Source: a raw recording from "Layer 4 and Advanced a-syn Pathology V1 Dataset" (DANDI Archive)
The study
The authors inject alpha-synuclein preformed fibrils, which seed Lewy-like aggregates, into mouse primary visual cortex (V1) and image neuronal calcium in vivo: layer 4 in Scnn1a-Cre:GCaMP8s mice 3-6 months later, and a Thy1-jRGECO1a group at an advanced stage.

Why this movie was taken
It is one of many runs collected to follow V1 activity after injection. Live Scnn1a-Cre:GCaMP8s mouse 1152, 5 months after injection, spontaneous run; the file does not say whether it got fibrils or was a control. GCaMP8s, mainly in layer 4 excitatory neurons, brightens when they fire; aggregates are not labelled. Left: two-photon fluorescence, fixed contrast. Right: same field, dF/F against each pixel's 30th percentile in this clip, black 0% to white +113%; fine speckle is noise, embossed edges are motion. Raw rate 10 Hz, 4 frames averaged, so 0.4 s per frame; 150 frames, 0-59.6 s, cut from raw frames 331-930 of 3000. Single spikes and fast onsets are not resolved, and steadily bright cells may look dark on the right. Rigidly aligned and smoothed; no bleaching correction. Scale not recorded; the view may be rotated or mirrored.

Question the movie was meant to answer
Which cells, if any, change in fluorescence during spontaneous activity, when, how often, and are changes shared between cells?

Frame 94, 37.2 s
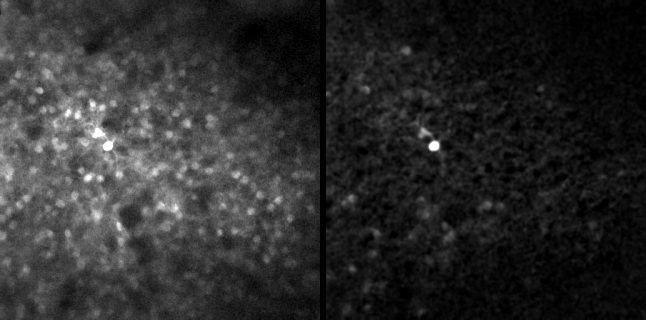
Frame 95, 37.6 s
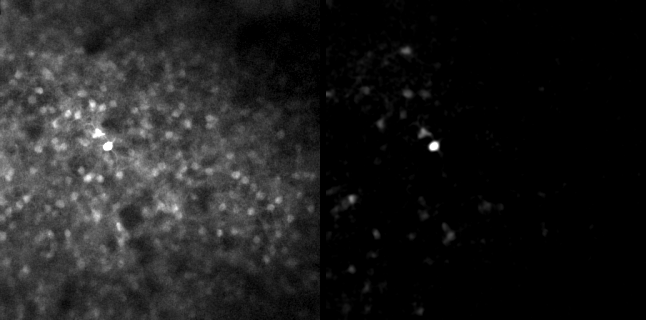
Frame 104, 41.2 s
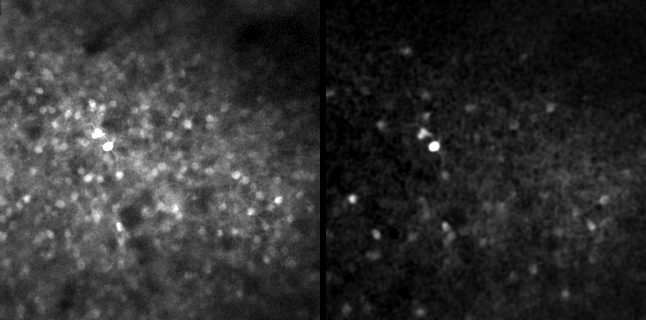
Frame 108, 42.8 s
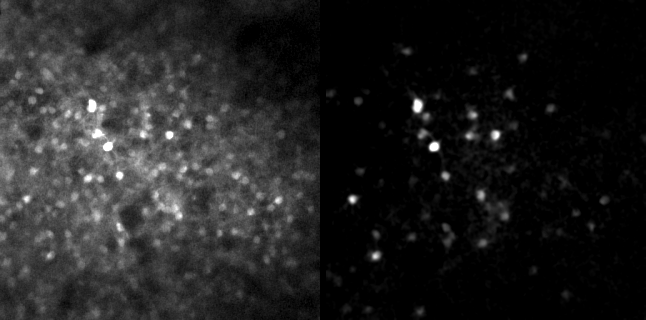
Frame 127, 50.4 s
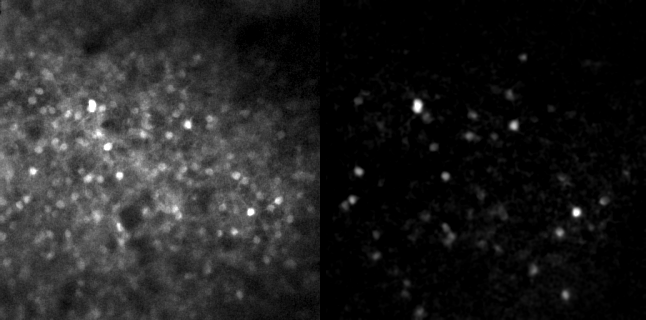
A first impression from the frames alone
One neuron goes from near baseline to about 8 s above the display limit. Seen: the soma is near baseline until 35.2 s, climbs over several steps, exceeds +113% dF/F from about 36.8 to 44.4 s, then lingers and is weak by 50.4 s. No other cell in view is comparably active at its onset. Known: GCaMP8s clears a brief burst in well under a second to about a second. Inference: sustained high-rate spiking, a calcium plateau, or slow clearance in a heavily loaded cell. Its bright baseline leaves open a high sensor load or a hyperexcitable cell. A link to synuclein cannot be judged.

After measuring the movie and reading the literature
One bright neuron's long bout is not unique
A neuron in the mouse visual cortex stayed strongly lit for about eight seconds and then faded over about ten more; a few other neurons did the same at that strength (8 of 1,362 counted, this one included), and a link to disease could not be tested.

Tests that could not be run come first. There are no treatment labels, so comparison with controls and any synuclein link are untested. The peak is clipped, the 10 Hz frames were not available, and spikes were not recorded, so repeated spiking cannot be told from a plateau potential.

What is seen: a very bright neuron leaves baseline at 35.2 s, reaches the display ceiling by 36.8 s, stays there to 44.4 s and is weak by 50.4 s. Its thin processes brighten with it.

Inside the plateau only unclipped processes can be read. After neuropil regression they fall from 0.30 to 0.18, rise to 0.24, then decline. The second rise is small, and the larger one in a check was partly background. The soma also re-rises near 47 s. This favours sustained or renewed activity over one burst with slow clearance. Isolated events in this clip halve in a median of 1.2 s, slower than the published 200 ms, and 7 of 49 take at least 4 s, so slow clearance keeps some weight.

The cell is not unique. At its own strength, at least 8 s above 60%, there are 4 of 228 cells here including it, 2 of 200 in another run of this mouse, 2 of 230 in another mouse and 0 of 704 in three movies with lower ceilings. At 30% the counts are 19 of 228 here and 42 of 1,134 elsewhere. So long moderate bouts are frequent in three movies and strong ones are rare. Nor is it alone: other cells join within seconds.

Focus is a real concern. Quiet-pixel texture shifts from 34 to 58 s and correlates 0.67 with the soma. Fifteen of 188 cells fell below earlier minima against none in control windows, while a second version found 0 of 207. The timing does not fit the plateau, but the 50-54 s tail may be focus or shared state.

Processing could have contributed. Clipping flattens the top and makes the plateau look steadier than it is. Averaging four frames hides fast peaks, and 1.2 px smoothing can mix in the touching structure. The clip is 60 s of 300 s, so how often this cell does it is unknown. None of these would create the unclipped process signal.

The nearest paper opened, PMC8643497, reports more spontaneous activity after fibrils with unchanged kinetics. What remains new is a description. No source paper was found.

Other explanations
1. Focus drift: about 10% for the main plateau, about 40% for the 50-54 s tail. For: texture shift with correlation 0.67; 15 of 188 cells below 0.9x their earlier minimum at 46-51.6 s, 10 of 188 at 57.6-59.6 s, 0 of 188 in two control windows; the last step down near 54 s coincides with the shift reversing. Against: a second form of the test, using the rest of the clip as reference, found 0 of 207 cells in every window, though that reference includes part of the slow shift. The soma rises steeply while the shift is gradual and falls at 44-46 s while the shift is maximal. A field-wide change in which cells are active would also give the shift.
2. Slow clearance or heavy indicator load: about 15%. For: very bright baseline; soma outlasts processes; 7 of 49 isolated events in this clip take >=4 s to halve. Against: sag, second rise and re-rise; the first decline is near the usual speed.
3. Depolarisation plateau or hyperexcitable cell: not separable from repeated spiking with a clipped peak at 0.4 s; inside the 70%.
4. Synuclein effect: not testable. PMC8643497 found unchanged transient kinetics after fibril seeding, but says GCaMP6 may be too slow to show small differences.
5. Pure display or lateral motion artefact: unlikely (under 5%); unclipped processes show the event and mean shifts between epochs are at most about 0.5 px.

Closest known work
Nearest: PMC8643497 (opened at passages). Same: fibril model, in vivo two-photon calcium imaging, more spontaneous activity. Differs: somatosensory layer 2/3, GCaMP6s, striatal injection, known controls; kinetics unchanged; no single-cell long bouts in the passages read. What is left as new is only a description of such bouts in this V1 dataset.
PMC10060165 (opened at passages): jGCaMP8s kinetics in mouse V1.
PMC9699699 (opened at passages): GCaMP6m occasionally gave ultralong events, and wider ones, in cultured neurons; different indicator and preparation.
PMC11452489 (opened at passages): plateau depolarisations of about 0.2-2 s give strong calcium signals, mostly in culture; shorter than this.
PMC5604087 (opened at passages): brief, widespread epileptiform events in some GCaMP6 lines; 0 of 7 Scnn1a;Camk2a;Ai93 mice.
Not opened: PMC5911487, PMC5030095 (search result only).

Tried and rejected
Left-panel soma amplitude: saturated, unusable. Un-regressed rim and process peaks: partly neuropil, so replaced by the regressed values. Rim pixels in a check were chosen with a stricter limit than in a check, so the two rims are not the same set. Focus drift as the whole event: not supported for the plateau, left open for the tail. Following the cell into other runs failed. Spread along a visible process to a cell to the south was seen once, with many other cells starting near 42 s, and was not pursued. My first version called the event ordinary from the 30% count; at the cell's own strength it is 8 of 1,362, so the claim is narrowed to 'not unique'.

